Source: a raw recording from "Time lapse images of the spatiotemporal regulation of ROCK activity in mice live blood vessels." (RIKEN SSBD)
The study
Subcutaneous arterioles of living mice were imaged by two-photon microscopy before and after focal laser ablation, a model of vasospasm. Mice carried FRET sensors for ROCK, ERK or PKA, or a calcium sensor; some were given drugs or PBS.

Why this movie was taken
It is one of several control-group recordings with the Rho kinase (ROCK) sensor. Top: total sensor fluorescence (structure, not activity). Bottom: FRET/CFP ratio over its baseline median, blue 0.8, green 1.05, red 1.3 (higher = more ROCK activity), dimmed where signal is weak, grey where a detector saturated. One optical plane, field 179 x 89 µm, 100 frames 1.69 s apart (0-167 s), each a mean of 3 raw frames. Frames 1-16 are baseline; 17-43 are black, with no images; imaging resumes at frame 44 (72 s). Ablation, possibly more than one shot, is inferred to fall in this pause; the saved target is 53% across, 86% down the field. The sensor is not specific to smooth muscle; ratios are uncalibrated and unreliable in burned tissue and flowing blood. Focus and motion are uncorrected, and small ratio shifts can come from focus. The last 20 s were cut.

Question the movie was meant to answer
Do ROCK activity and the shape of the arteriole differ before and after focal laser ablation, and if so where and when?

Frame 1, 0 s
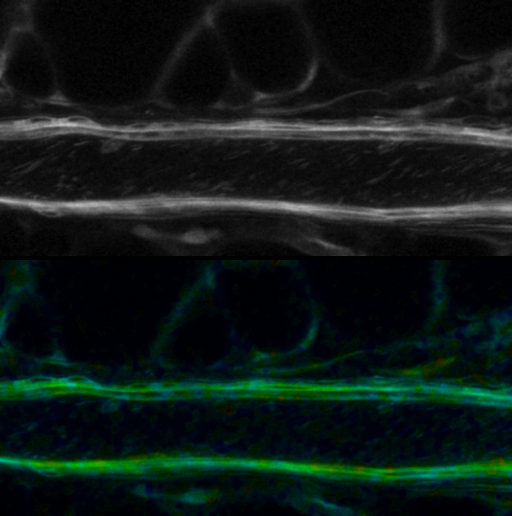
This is a subcutaneous arteriole cut lengthwise by the optical plane, carrying blood between two walls, with fat cells alongside whose thin cytoplasmic rims surround dark lipid droplets. The wall is probably endothelium inside circumferential smooth muscle, with adventitial cells outside, but the sensor does not tell these layers apart. Smooth muscle sets the calibre: in arteries generally, calcium activates myosin light chain kinase, while ROCK inhibits myosin phosphatase, so myosin stays phosphorylated and tone persists. Focal ablation will ask whether local injury raises ROCK activity and narrows the vessel, and whether either response spreads along the wall. The saved target lies at the outer edge of the lower wall, near mid-field.

At baseline the arteriole is open and even in calibre, with a lumen about 20 µm wide between layered walls several micrometres thick and no focal constriction. Short oblique streaks in the lumen fit sensor-bearing blood cells, probably leukocytes or platelets, moving during the scan, so blood is probably flowing. The FRET/CFP ratio sits near its baseline median along both walls, with only scattered specks and no coherent hot spot. This shows an undisturbed reference state, not absent ROCK activity, because resting tone may already include some.

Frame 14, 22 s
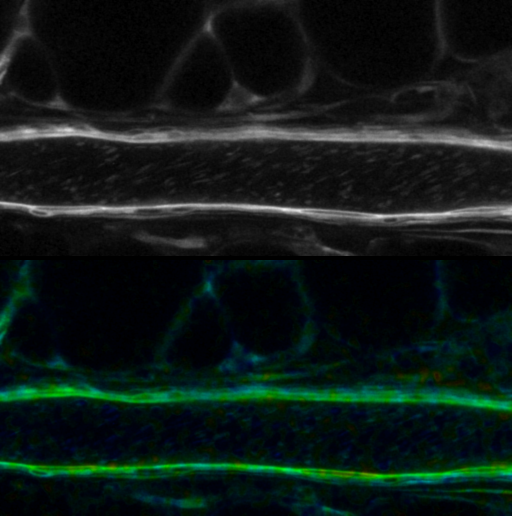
The arteriole holds its resting state, with no sign that its muscle is constricting or relaxing. Its lumen stays open and even at just over 20 µm, and streaks cross it throughout, so blood is probably still flowing. Both walls alternate between thin and broad from one sampled moment to the next, and the fat cell outlines and perivascular strands shift too. Breathing or pulse is probably moving the tissue through the optical plane; smooth muscle tone would not be expected to reverse this quickly. My earlier wall thickness therefore depends partly on the plane and is a poor measure of contraction.

In the sharper views, axially elongated dark ovals appear within or along the outer side of the walls. They are probably nuclei, perhaps adventitial, if the sensor is kept in the cytoplasm. The FRET/CFP ratio remains near its baseline median along both walls; its thin raised patches come and go with focus, so they do not show a local rise in ROCK activity.

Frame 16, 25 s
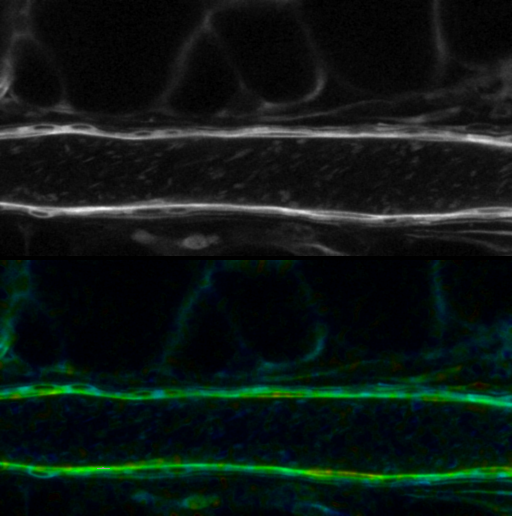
The arteriole reaches the recording pause in its resting state: open, evenly wide at just over 20 µm, and without a coherent ROCK response. The upper wall thins from a broad band to fine layers within about 3 s, but the lumen barely changes. The perivascular cell below the vessel also goes from one elongated body to two separate ones, so tissue is probably still shifting through the optical plane.

The clearer section shows paired axial ovals, about 8 µm long, on the outer side of the upper wall. Circumferential smooth muscle nuclei would be cut across here, so adventitial nuclei remain likelier. Some luminal signals are rounder than streaks, perhaps slower blood cells, but flow speed cannot be read.

One correction: a thin, slightly raised ratio strip on the lower wall, beyond mid-field and near the saved target, persists throughout this interval. It precedes the pause, so a similar strip afterwards would not by itself indicate an injury response.

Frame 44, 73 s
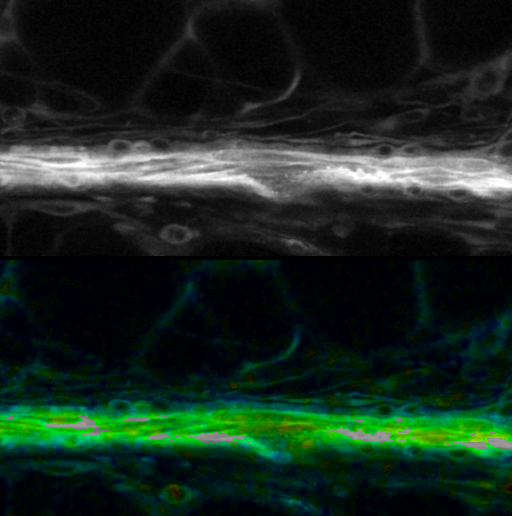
The arteriole has probably constricted strongly during the pause, along the whole visible segment and not only at the injury. Its outer width has roughly halved, from about 30 to 15-18 µm, and both edges have moved inward while the neighbouring fat cells shifted only slightly. The open lumen and blood cell streaks are gone, replaced by bright longitudinal ridges, probably inner wall layers folded as the muscle ring shortened. The perivascular cell below now shows its nucleus, so the plane has also shifted; a section grazing the wall could exaggerate the narrowing, and loss of flow is unproven.

A dim, granular notch interrupts the lower wall near the saved target, consistent with burned cells.

The FRET/CFP ratio stays mostly near baseline, with modest raised patches beside the notch and farther along, and saturation hides the brightest wall. Constriction is therefore present without a clear ROCK rise. Calcium-driven myosin phosphorylation, spreading between coupled cells, could explain this, but its onset was not recorded.

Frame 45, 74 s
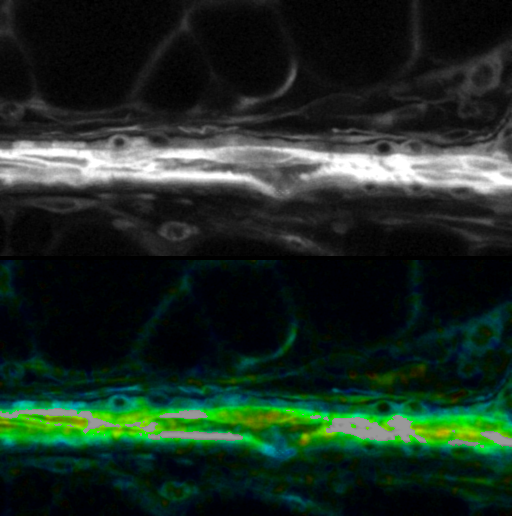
The arteriole stays constricted, still about 16 µm across, and a sharper plane shows how the narrowing is built. The lumen is not entirely gone, as I suggested: narrow dark slits, at most a few micrometres wide, lie between bright inner layers left of the notch, probably residual lumen between folded intima. No blood streaks can be followed in them. This appeared within 1.7 s at unchanged outer width, so it reflects focus, not relaxation.

The dimmer outer layer of the upper wall now resolves into blocks and round, dark nuclei about 5 µm across. These suit circumferential smooth muscle cells cut across, so some nuclei I called adventitial may be muscle. A kinked strand just outside suggests connective tissue left slack as the vessel narrowed.

The notch remains dim, and its low ratio may reflect burning, not lower ROCK activity. A modestly raised patch facing it persists from 73 s, alongside similar patches farther away. Wider saturation leaves a local ROCK rise unproven.

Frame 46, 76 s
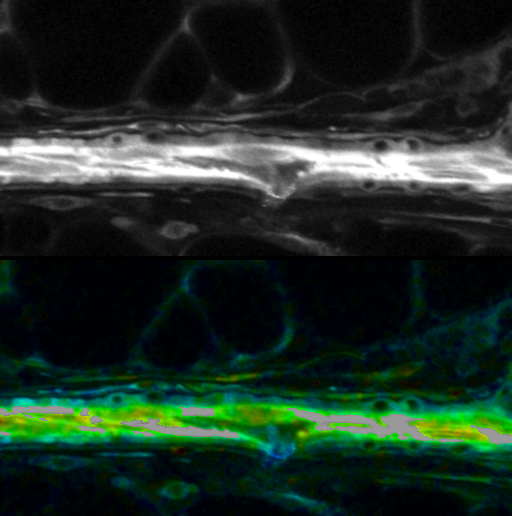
The arteriole holds its constriction, still about 16 µm across, with neither relaxation nor further narrowing. The plane has moved slightly, and the longitudinal slits and inner ridges have rearranged without a change in outer width, so this is probably another level through the folded intima.

The muscle reading gains support: left of the notch both outer edges are scalloped into small blocks, and right of it rounded dark nuclei line both walls, as expected of contracted circumferential cells cut across. These outer blocks sit at or slightly below the baseline ratio, while the raised patches lie mostly deeper in the vessel. Readable outer muscle therefore shows no ROCK rise accompanying its shortening, though saturation hides much of the inner wall.

At the notch, bright grains now rim the outer edge around a dark wedge. Their low ratio fits autofluorescent burned debris rather than ROCK inhibition. No blood cells can be seen escaping, so a breach of the wall is unproven.

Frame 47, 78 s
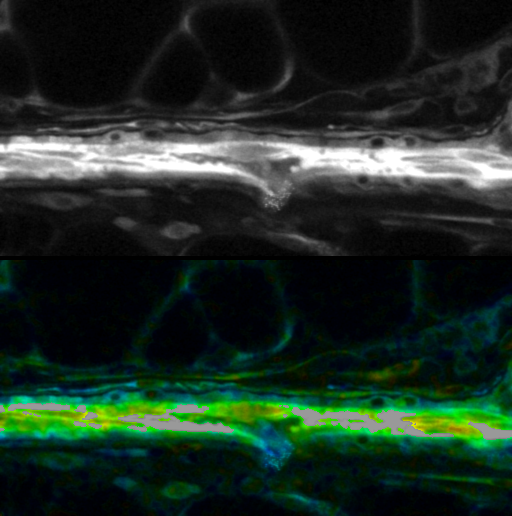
The arteriole holds its constriction, and muscle length looks steady on this timescale. Beyond the notch, the paired nuclei in both walls move about 1 µm the same way and stay about 14 µm apart, so the vessel was carried along by tissue motion rather than squeezed. The outer width remains about 16 µm.

At the notch, the bright grains now fill a patch where they had lined a rim, and the low-ratio area grows with them. A slightly different level through burned, autofluorescent debris explains this best; a spreading injury or platelets gathering there cannot be excluded from one step.

Left of the notch, the inner ridge facing the slit has fine teeth, probably intima buckled where the shortened muscle cells press inward. The raised ratio patch opposite the notch has lasted since 73 s, so it is not single-frame noise, but similar patches far along the vessel also persist. That gives no evidence for ROCK activity centred on the injury, and the outer muscle still reads at or below baseline.

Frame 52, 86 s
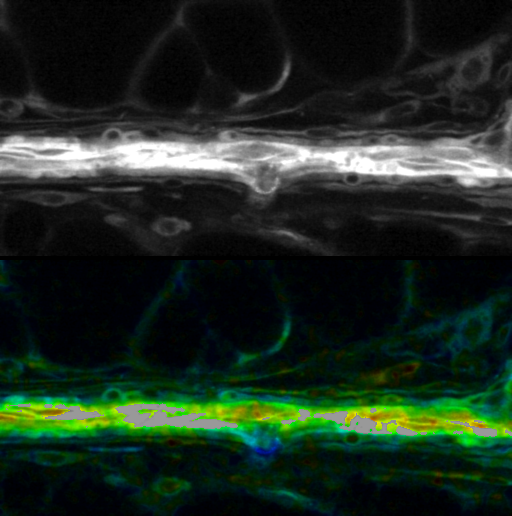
The arteriole stays constricted, about 14-16 µm across, with only narrow slits between its folded inner layers. Its muscle shows no relaxation over these 8 s, and the small width differences are no larger than the focus changes. The injury and the perivascular cell below it move together by about 4 µm, so tissue motion carries both.

At the injury, the burned wall now appears as a rounded outward bulge, 8-9 µm wide, with a thin curved rim that persists from 83 s. This could be a pouch of damaged wall or a plug of debris, perhaps with platelets; no blood is seen leaving it. Its grains fade, return and fade again as the plane shifts, which weakens my suggestion of spreading injury or platelet build-up. The rim's very low ratio still fits autofluorescence.

The readable wall's ratio has crept up by about 3% since 78 s, while neighbouring fat stays within about 3%. Outer muscle on the near side is climbing back from below baseline, and the inner region facing the injury has gone from about 1.10 to 1.14. ROCK activity may therefore be rising slowly, after the muscle had already shortened, although a shift this small could partly be focus. It is widespread, so no response centred on the injury is established.

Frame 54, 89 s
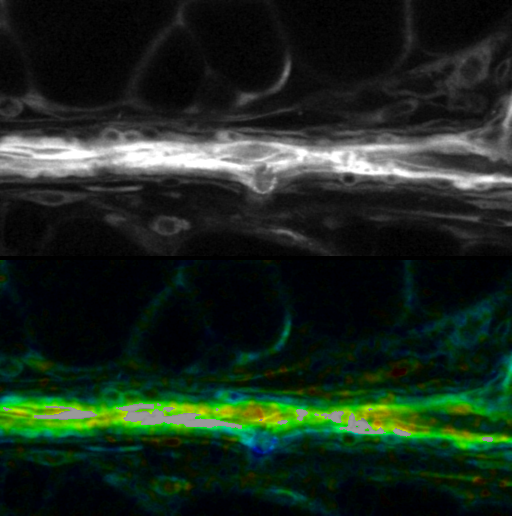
The arteriole is probably starting to reopen at its far end beyond the injury, while the segments at and before the injury stay constricted. At 86 s that end held only slits between folded inner layers. Those folds smear at 88 s, and by 89 s a single dark lumen lies there, about 5-6 µm wide at the field edge and tapering toward the injury. The upper wall has moved outward by 2-3 µm while the lower wall barely moves, so more than the inner folds has changed.

Blood pressure may be forcing blood into the collapsed segment, helped by some muscle relaxation; opening this fast suggests passive distension. A focus shift contributes, as some wall nuclei change and the vessel dims, so the opening needs to last. No blood cells can be followed in it.

The damaged bulge is unchanged. The outer upper wall of the reopening segment reads about 4-5% above its baseline, a rise that began while it was still shut. Reopening therefore does not start with a readable fall in ROCK activity; if tone is dropping, something else, such as falling calcium, probably leads. The patch facing the injury also persists.

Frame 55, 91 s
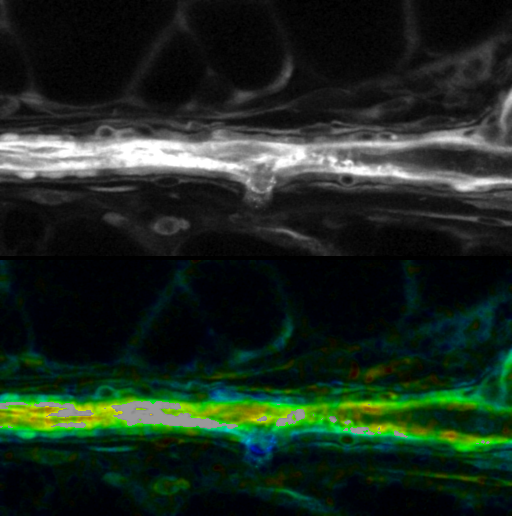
The arteriole keeps reopening beyond the injury, and the open segment is extending back toward it, which strengthens the case for real reopening. The lumen at the far end widens from about 5-6 to 8 µm, and its tapered tip advances 10-15 µm, to about 45 µm from the injury. The walls have separated by 2-3 µm while a ringed nucleus beside the lower wall stays put, so tissue shift alone does not explain it, though focus has changed. Pressure probably peels the folded inner layers apart as blood or plasma refills from the far end, possibly with muscle relaxing; the fluid's direction is unseen.

Bright grains line the lower side of the taper. They may be obliquely cut intimal folds, or platelets or other blood cells. The segment before the injury remains about 15 µm across.

Grains now extend outside the damaged bulge, but a haze was already there, so leakage is unproven. The opening upper wall reads several percent above baseline along its length, not only in patches, while the lower wall stays near baseline; neither shows a fall in ROCK activity.

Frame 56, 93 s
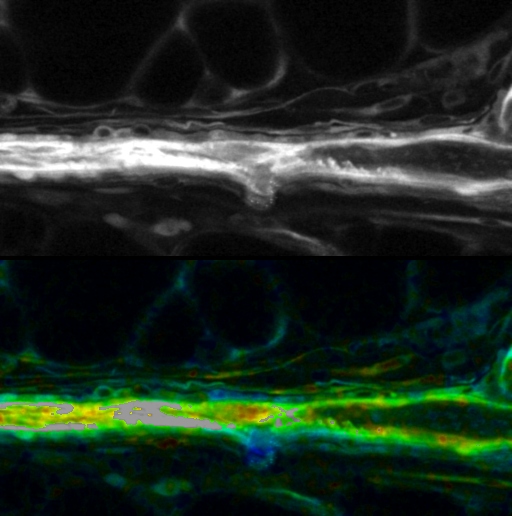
The arteriole's reopening has now come close to the injury, probably as pressure peels apart the folded inner layers. The lumen tip advances about 25 µm in 1.7 s, to roughly 20 µm from the damage, and the far lumen widens from about 8 to 11 µm. Near the advancing tip, the upper wall nuclei move outward by about 1 µm and the lower wall moves the other way, so the tube is widening. Slow, even muscle relaxation would not easily give such a front, although the plane has also shifted.

The grains beside the taper are now a row of teeth on the lower wall, favouring intimal folds not yet flattened over loose blood cells; adherent platelets remain possible. Faint luminal specks may be blood cells, but flow is unproven.

The segment before the injury stays constricted. The upper wall of the reopening segment reads about 7% above its baseline, the lower wall at or just below. The inner layer facing the injury has climbed from about 1.08 at 73-76 s to 1.15, while the outer muscle directly behind it reads about 0.91. Such opposite shifts a few micrometres apart are hard to get from focus. They suggest raised ROCK activity in the inner layer, or damage to the muscle behind it.

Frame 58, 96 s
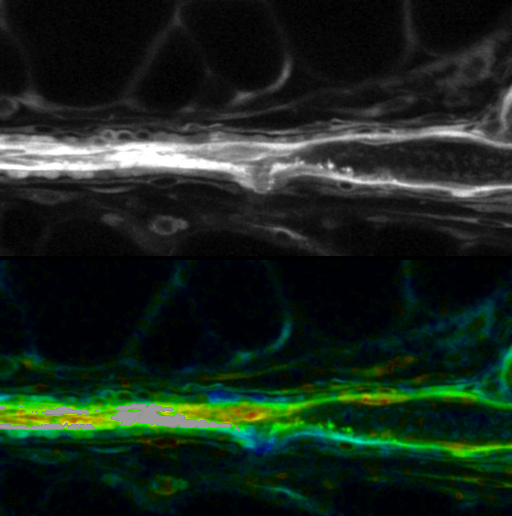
The arteriole beyond the injury keeps distending, but the opening front slows as it reaches the damage. The lumen tip advances only about 9 µm in 3 s, to roughly 14 µm from the injury, while the lumen behind it widens from 8-9 to about 12-14 µm near mid-segment and to 15 µm farther along. The lower wall thins into a sharp line, as expected if pressure is flattening its folds. More specks fill this lumen, probably blood cells, but they lack the long baseline streaks, so brisk flow is not shown.

A few bright beads stay attached to the lower wall as it smooths. This weakens my intimal fold reading and favours adherent platelets or blebbing endothelium. The smaller bulge probably reflects a plane shift, since the perivascular nucleus reappears.

The segment before the injury stays constricted. The two walls of the reopened segment differ: the upper reads about 7% above baseline, whereas the lower, beside the injury, reads at or below it, which focus and nearby burned tissue could explain. Dilation at the same place and time therefore goes with raised ratio on one wall and not the other, so local ROCK activity does not set it. The raised patch facing the injury persists without strengthening.

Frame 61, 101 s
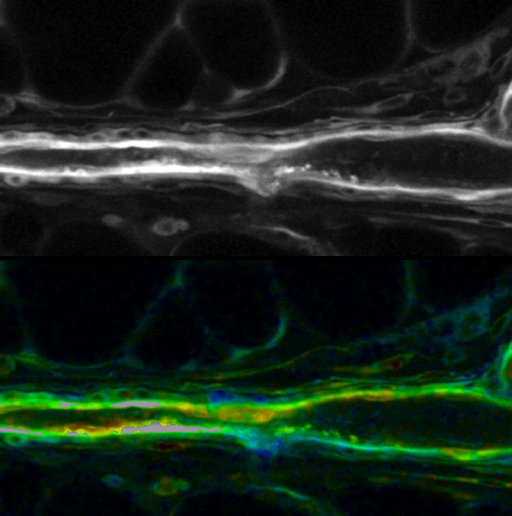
The arteriole now reopens on the near side of the injury too, leaving the damaged stretch as its narrowest point. At 98-100 s a dark slit appears between the folded layers and runs from beside the injury back into the near segment; by 101 s it has become a lumen 5-6 µm wide and about 65 µm long, tapering toward the injury. The upper muscle nuclei and lower wall move outward by roughly 1 µm or less in opposite directions, so most of the new space comes from unfolding. The perivascular cell shows the same nuclear profile as at 96 s, when this segment was closed, which argues against focus alone.

Such sudden opening again suits pressure refilling a collapsed tube, perhaps after partial muscle relaxation. Because the slit reaches the injury before the lumen widens, fluid may have squeezed past the damage from the far segment. Entry from the near end is also possible, as no moving cells show the direction.

Less of the inner wall saturates as it spreads. The readable outer muscle of this segment has risen from about 4% below baseline at 73-77 s to a few percent above it now, most of that change while the vessel was still shut. Relaxation here therefore accompanies raised, not lowered, ROCK sensor ratio. The patch facing the injury persists.

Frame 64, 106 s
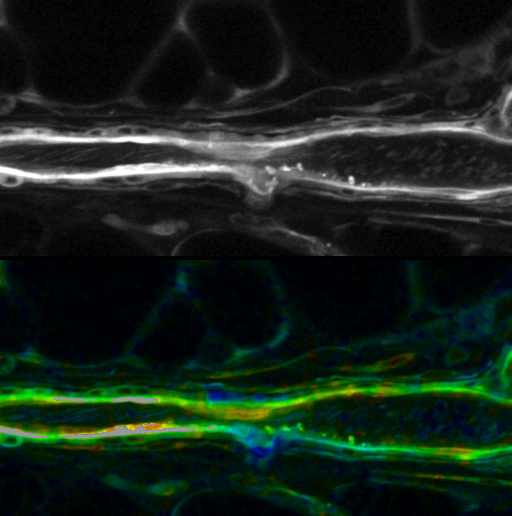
Blood has probably begun flowing again through the arteriole. In the segment before the injury, the lumen widens from about 5-6 to 8-9 µm; it holds only faint specks until 105 s, then fills by 106 s with long oblique streaks like those at baseline. Beyond the injury, where width has changed little, specks turn into many short streaks, which suggests slower cells. Equal flow would move faster through the narrower segment, so one connected stream fits. The streaks tilt in the same sense as before the pause, so flow has probably resumed in its original direction, though which way that runs along the vessel cannot be read from tilt alone.

Steady flow needs an outlet, so the damaged stretch is probably not sealed: the narrow gap under the inner pad may carry blood past it, partly out of plane, unless a side branch drains it.

The near lower wall's inner bumps flatten, supporting unfolding, although focus shifted by 106 s. Beads beside the injury stay attached, favouring adherent platelets or blebs. The raised patch facing the injury persists. Both near walls and the far upper wall now read roughly 5% above baseline, whereas the far lower wall does not, so any ROCK rise is broad but uneven.

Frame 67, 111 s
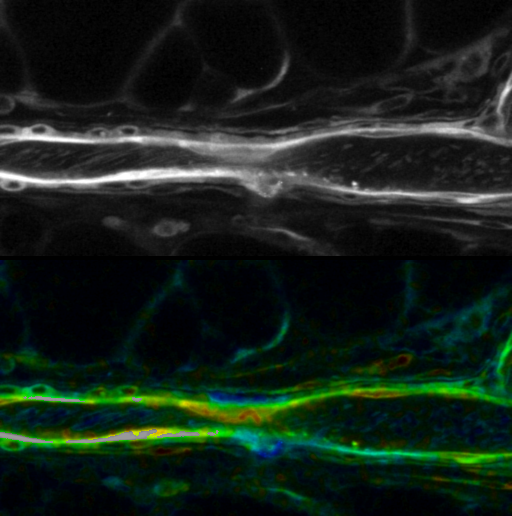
The arteriole keeps dilating on both sides of the injury while blood runs through it, leaving the damaged stretch as a throat. The segment before the injury widens from about 9 to 11 µm at its broadest, and its inner bumps smooth further. A lower muscle nucleus moves outward about 1 µm while the upper ones hardly move, so the muscle ring is probably lengthening as pressure stretches it or tone falls; some focus shift contributes. Beyond the injury the lumen is about 19 µm wide, still short of its resting 24 µm or so.

Streaks persist on both sides, shorter in the wider part, supporting connected flow through the dim slit at the throat.

Most beads beside the injury fade, leaving one distinct. Flow may have dislodged them, or they left the plane, so firm attachment is now doubtful.

Opposite the injury, the inner raised ratio is slightly stronger, about 1.15-1.17, and a sharply bounded block of outer wall at about 0.87 lies directly against it. Both have moved away from baseline since 73 s in opposite directions, so focus alone hardly explains the contrast, though damaged muscle could explain the low block. Local ROCK activation in the inner layer is probable but not proven. Elsewhere the walls stay about 5% above baseline as they dilate.

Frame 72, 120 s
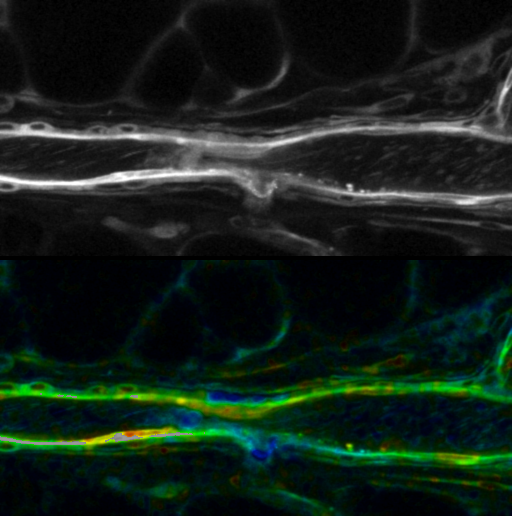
A soft mass has appeared in the lumen at the mouth of the throat, probably a platelet-rich clot or packed blood cells caught beside the injured wall. Haze first fills the space nearest the throat at 118 s; by 120 s a granular, cloudy mass spans the lumen and reaches about 20 µm into the near segment. The perivascular cell's profile at 118 s matches 111-113 s, when this lumen was clear, so focus alone is unlikely. Its low ratio resembles that of blood and cannot be read as ROCK activity.

Streaks continue on both sides, so the mass has not demonstrably stopped flow. The near lumen widens slightly, from about 11 to 12-13 µm, fitting further relaxation or pressure behind a partial obstruction; flow direction remains unknown.

Several beads beyond the injury return, so their earlier fading was mostly a plane shift, not dislodgement. The raised ratio facing the injury persists without further strengthening, while an equally high patch lies along the distant near-side lower wall. ROCK activation is still not shown to centre on the damage.

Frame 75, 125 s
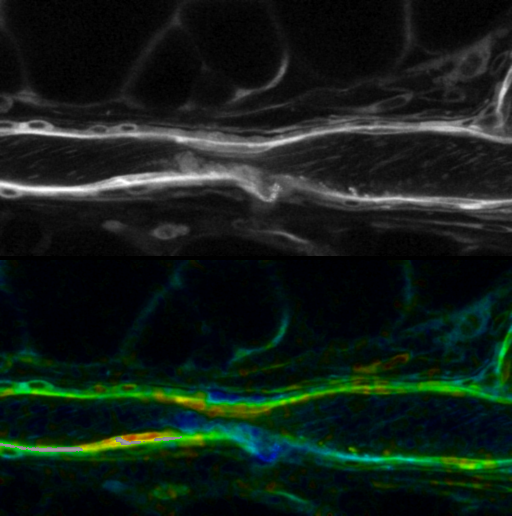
The arteriole is probably clearing its throat: the mass no longer spans the lumen but lies against the injured wall, leaving a channel along the opposite side. The bridge is still there at 121 s, then by 123-125 s it is a compact, grainy mound on the lower wall, joined to a soft layer reaching the injury. Loosely packed blood cells may have washed away from a stickier, platelet-rich core, so the earlier bridge was probably not a firm clot. The perivascular nucleus sharpens, so a plane shift contributes.

Longer streaks beyond the injury suggest faster flow through the wider channel. The near lumen widens from about 14 to 16-17 µm as its lower wall and muscle nucleus move outward 2 µm while the perivascular cell stays put, which supports real dilation through pressure, falling tone or both.

The raised ratio facing the injury and the near-side lower patch both persist, so dilation still comes without a clear fall in ROCK activity.

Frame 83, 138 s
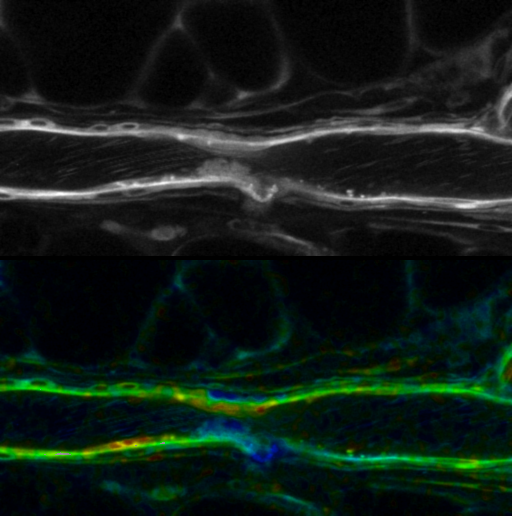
The arteriole is still dilating while the clot-like mass breaks down and partly rebuilds. The near lumen widens from about 16 to 19 µm at its broadest, mainly because the lower wall moves outward about 2 µm. Recovery is graded: the near segment 30-45 µm from the injury is still about a quarter narrower than at rest, and the far lumen, about 21-22 µm, is some 10-15% short. The wall around the damage therefore relaxes last, or is held in by injured tissue.

The mound's near lump is still sharp at 127 s, ghostly at 128 s and gone by 130 s. The perivascular nucleus matches 125 s afterwards, so focus alone is unlikely; the lump probably tore away. The remainder, closer to the injury, then grows again, roughly doubling in area by 138 s into a lumpy mound 6-8 µm high, probably platelet-rich. Longer near-side streaks suggest faster blood; flow direction is unknown.

Beads appear along the near lower wall at 137 s with a plane shift, so they may have been there before. Their ratio resembles the wall's, unlike the low-ratio mound, modestly favouring endothelial blebs over platelets.

The raised patch facing the injury persists, and both near walls and the far upper wall remain 4-5% or more above baseline. Dilation thus proceeds without a ROCK fall.

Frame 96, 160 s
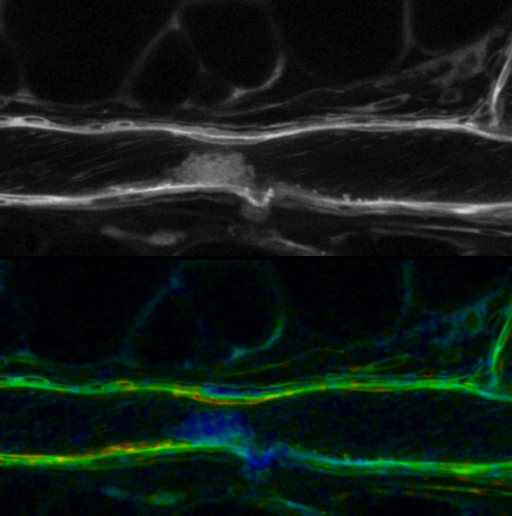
The arteriole loses most of its clot and begins rebuilding it while the wall keeps relaxing. The mound grows until 142 s. At 144 s it turns hazy, and a broad oblique band with the same low ratio, far larger than any passing cell, crosses the near lumen; by 145 s both the band and most of the mound are gone. A piece has probably torn off and been swept away, smeared by the scan as it moved. In laser-injured arterioles elsewhere, embolization is likewise a rapid drop in clot volume [PMC10771506]. From 148 s the mound regrows, to about 11-12 µm high and 28 µm long at 160 s, presumably as passing platelets adhere. The injured pouch looks alike at 148 and 157 s, so this is not focus alone.

Because the piece appears on the near side, blood probably runs from the far end past the injury into the near segment. The order of reopening and the frayed near edge agree. The streaks keep their baseline tilt, so the direction has probably not changed.

The near lumen reaches about 22 µm at the end away from the injury, but is still 10-15% narrow closer in, and the throat has widened by roughly 3 µm. Raised ratio persists opposite the injury and along most of the wall, so dilation still lacks a ROCK fall; the clot's low ratio is uninterpretable.

